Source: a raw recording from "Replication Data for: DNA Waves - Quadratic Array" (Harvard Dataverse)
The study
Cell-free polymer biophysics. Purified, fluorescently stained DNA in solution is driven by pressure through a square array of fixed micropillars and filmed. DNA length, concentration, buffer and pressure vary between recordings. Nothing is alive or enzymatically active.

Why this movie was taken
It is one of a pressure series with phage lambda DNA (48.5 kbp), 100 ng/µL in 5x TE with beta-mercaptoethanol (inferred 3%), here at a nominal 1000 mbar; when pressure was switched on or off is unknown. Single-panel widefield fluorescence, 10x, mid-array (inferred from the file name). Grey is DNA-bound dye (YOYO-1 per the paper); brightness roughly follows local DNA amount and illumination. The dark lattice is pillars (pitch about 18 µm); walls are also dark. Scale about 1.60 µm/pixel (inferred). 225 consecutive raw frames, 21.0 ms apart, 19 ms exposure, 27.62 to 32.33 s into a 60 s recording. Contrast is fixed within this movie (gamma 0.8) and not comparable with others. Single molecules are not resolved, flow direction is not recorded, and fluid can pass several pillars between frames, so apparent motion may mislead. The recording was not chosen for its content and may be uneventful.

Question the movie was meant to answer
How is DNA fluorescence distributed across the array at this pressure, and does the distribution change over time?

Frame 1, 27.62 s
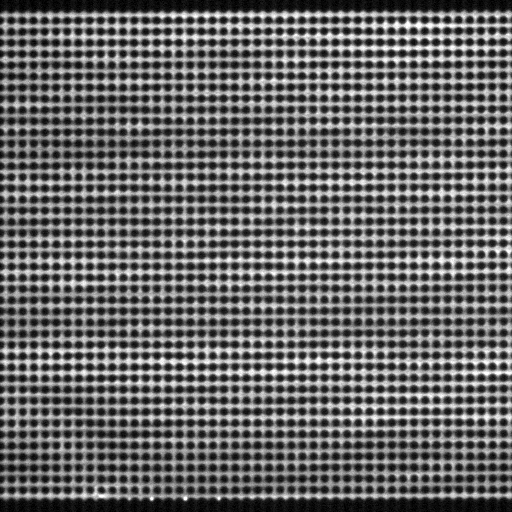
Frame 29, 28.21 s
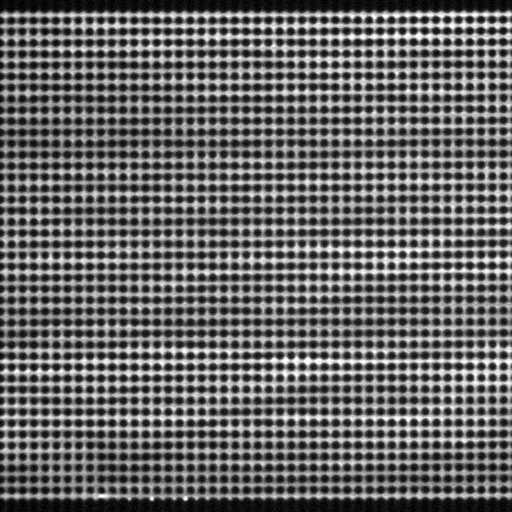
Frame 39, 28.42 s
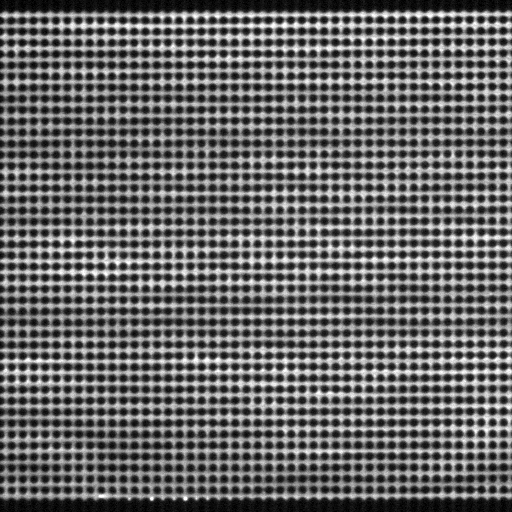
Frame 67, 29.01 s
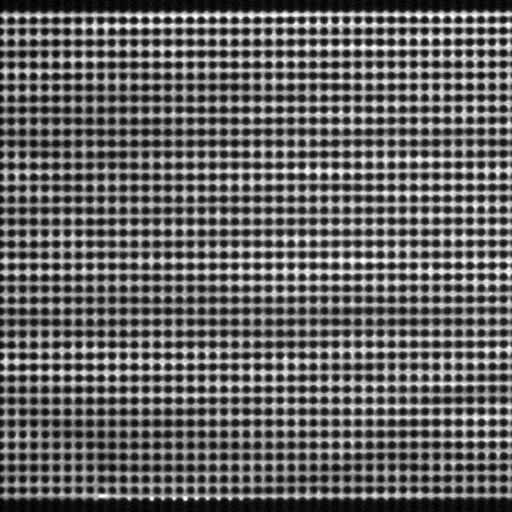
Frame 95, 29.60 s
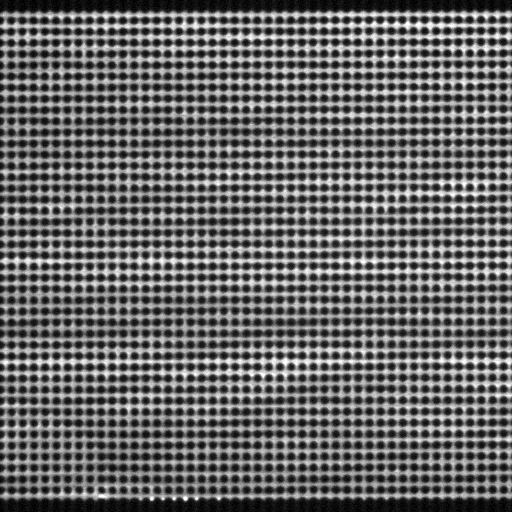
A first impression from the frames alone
Wall pockets load with DNA slowly and lose it abruptly, often in neighbouring pairs. Seen: points along one wall brighten over one to several seconds, then most go dark within a frame or two, at about 27.70, 29.1, 29.25, 29.59, 29.76, 29.98 and 31.77 s. The last three are losses from neighbouring pairs. Other pockets in the same light persist, which argues against bleaching or lamp flicker. Known: gap vortices that accumulate and shed DNA were described in a related array (PMC10893274). Inference: each pocket is a relaxation oscillator, perhaps a recirculation that traps DNA until drag or elastic stress exceeds a limit, and one release disturbs its neighbour. The pairing is suggestive, but there are few events.

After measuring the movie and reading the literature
DNA pockets behind a stuck speck empty in pairs
In one recording, eleven small gaps along a wall, just past a stuck bright speck, slowly filled with DNA and then suddenly lost it, and 10 of the 13 losses came in pairs of neighbouring gaps.

Three things are not shown. The cause cannot be tested, because there is one stuck object in one movie. Ejection of the lost DNA downstream was tested and not found: 0 of 7 release groups had an unusual excess to the right, and one had an excess to the left. A fixed release threshold is contradicted in 3 of 11 pockets.

What is seen is clear. DNA solution is pushed past a square lattice of pillars, and half-gaps along the bottom wall form a row of recesses. In all 11 consecutive recesses of one stretch, brightness builds gradually for one to five seconds and then drops, 13 times in all, within one to four frames. The first reader's seven times are right. The frames are raw and consecutive, with no duplicates and no measured drift, and neighbours keep brightening while one darkens, so projection, averaging, excerpting, lamp or bleaching would not produce this. The excerpt does limit the count of complete cycles, and contrast scaling makes amplitudes approximate.

Ten of the 13 losses form five adjacent pairs within three frames. Chance gives fewer than one, whether times are shifted, labels are shuffled, or each loss is moved only within the period when its recess was already loaded (p at most 0.0005). The left recess goes first in four of five pairs, by 21-34 ms. Four of five is too few to prove a direction, and whether one washout triggers the next is untested. Lane brightness before the first loss was ordinary in 8 groups (p=0.98), but an unseen velocity pulse could still empty both.

The first reader missed the location. The active stretch begins just past a static saturated speck at the wall, on what is taken as its downstream side because structures in other movies move that way. Beside it, fluctuations in the pillar gaps fall to 0.58 of the flanking level in the row nearest the wall, recovering by the fifth row. In the four other movies the ratio stays between 0.83 and 1.07, and they lack both the speck and the paired losses. This fits a sheltered wake with dead zones that load and wash out. Against a strict need for the speck, weaker unpaired versions occur farther along this wall and in one of four other movies. Recirculation and elastic stress are inference.

The nearest paper I opened, PMC10893274, describes accumulation and shedding in pillar-gap vortices, and shedding that cascades to downstream vortices. The source paper could not be found openly. What remains new is modest: wall recesses beside a stuck object, and losses in pairs.

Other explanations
1. Adsorbed aggregates detaching at random: 10%. For: nearby clog, sudden loss, no fixed threshold. Against: smooth refilling in the same pockets from the same base and 5 pairs where random timing gives under 1.
2. A shared outside disturbance empties both neighbours: 25%. For: pockets share slow wiggles (mean correlation 0.59). Against: wall-lane brightness just before the first loss in 8 groups is ordinary (mean z 0.01, p=0.98) and frame-to-frame change shows no consistent rank (0.15-0.91); only two pockets empty. The z values scatter both ways (-1.98 to 1.18), and a velocity pulse without brightness change is not excluded.
3. Entangled DNA bridging two pockets and leaving together: 10%. Not testable at this resolution.
4. Chance pairing: about 1%, allowing for the window chosen after looking.
5. Bleaching, lamp, focus, drift, duplicated frames: under 1%.
6. Pressure near 1000 mbar rather than the clog: 20%. Against: the activity and calm zone are local to one wall and one stretch.

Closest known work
PMC10893274 (opened, passages only) is nearest. Same: DNA in pillar arrays including quadratic ones; periodic accumulation and shedding of DNA in pillar-gap vortices; in a sparse array, shedding a blob destabilises downstream vortices in the same column, giving cascade shedding. Different: interior gaps, and cascades. Left as new: side-wall recesses, a stretch beside a stuck object, and losses confined to two neighbours.
PMC10603618 (opened, passages). Same: build-up in vortices that then vanish, likened to dead-zone washing. Different: triangular pillars, tied to device-wide waves.
Kawale et al. 2017 (dead zone washing; shedding disturbs downstream vortices): known only through PMC10893274, not opened.
PMC9788517 (not opened, abstract): viscoelastic flooding of dead ends, distantly related.

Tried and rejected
- Downstream ejection: 0 of 7 groups show an unusual right-side excess; 1 of 7 (f113) shows a left-side excess. Withdrawn.
- Dark or bright lane wave as trigger: suggested by eye, not supported over all 14 detections (p=0.46) or over 8 groups (p=0.98). Lane unsteadiness: no consistent rank.
- Fixed threshold: contradicted in 3 of 11 pockets; x218 was reproducible (149, 147).
- Automatic drop search: recovers the visible events (positive control) except f4, outside its window; gives one false drop (x185 f24) and many low-amplitude calls on noisy top walls (11 drops, 8 rises at 422 mbar), so only large or sustained cases were accepted.
- Repeat in strong form at other pressures: 0 of 4.
- Waiting times: too few cycles in a 4.7 s excerpt. The full 60 s, flow tracers and a second clog were not available.

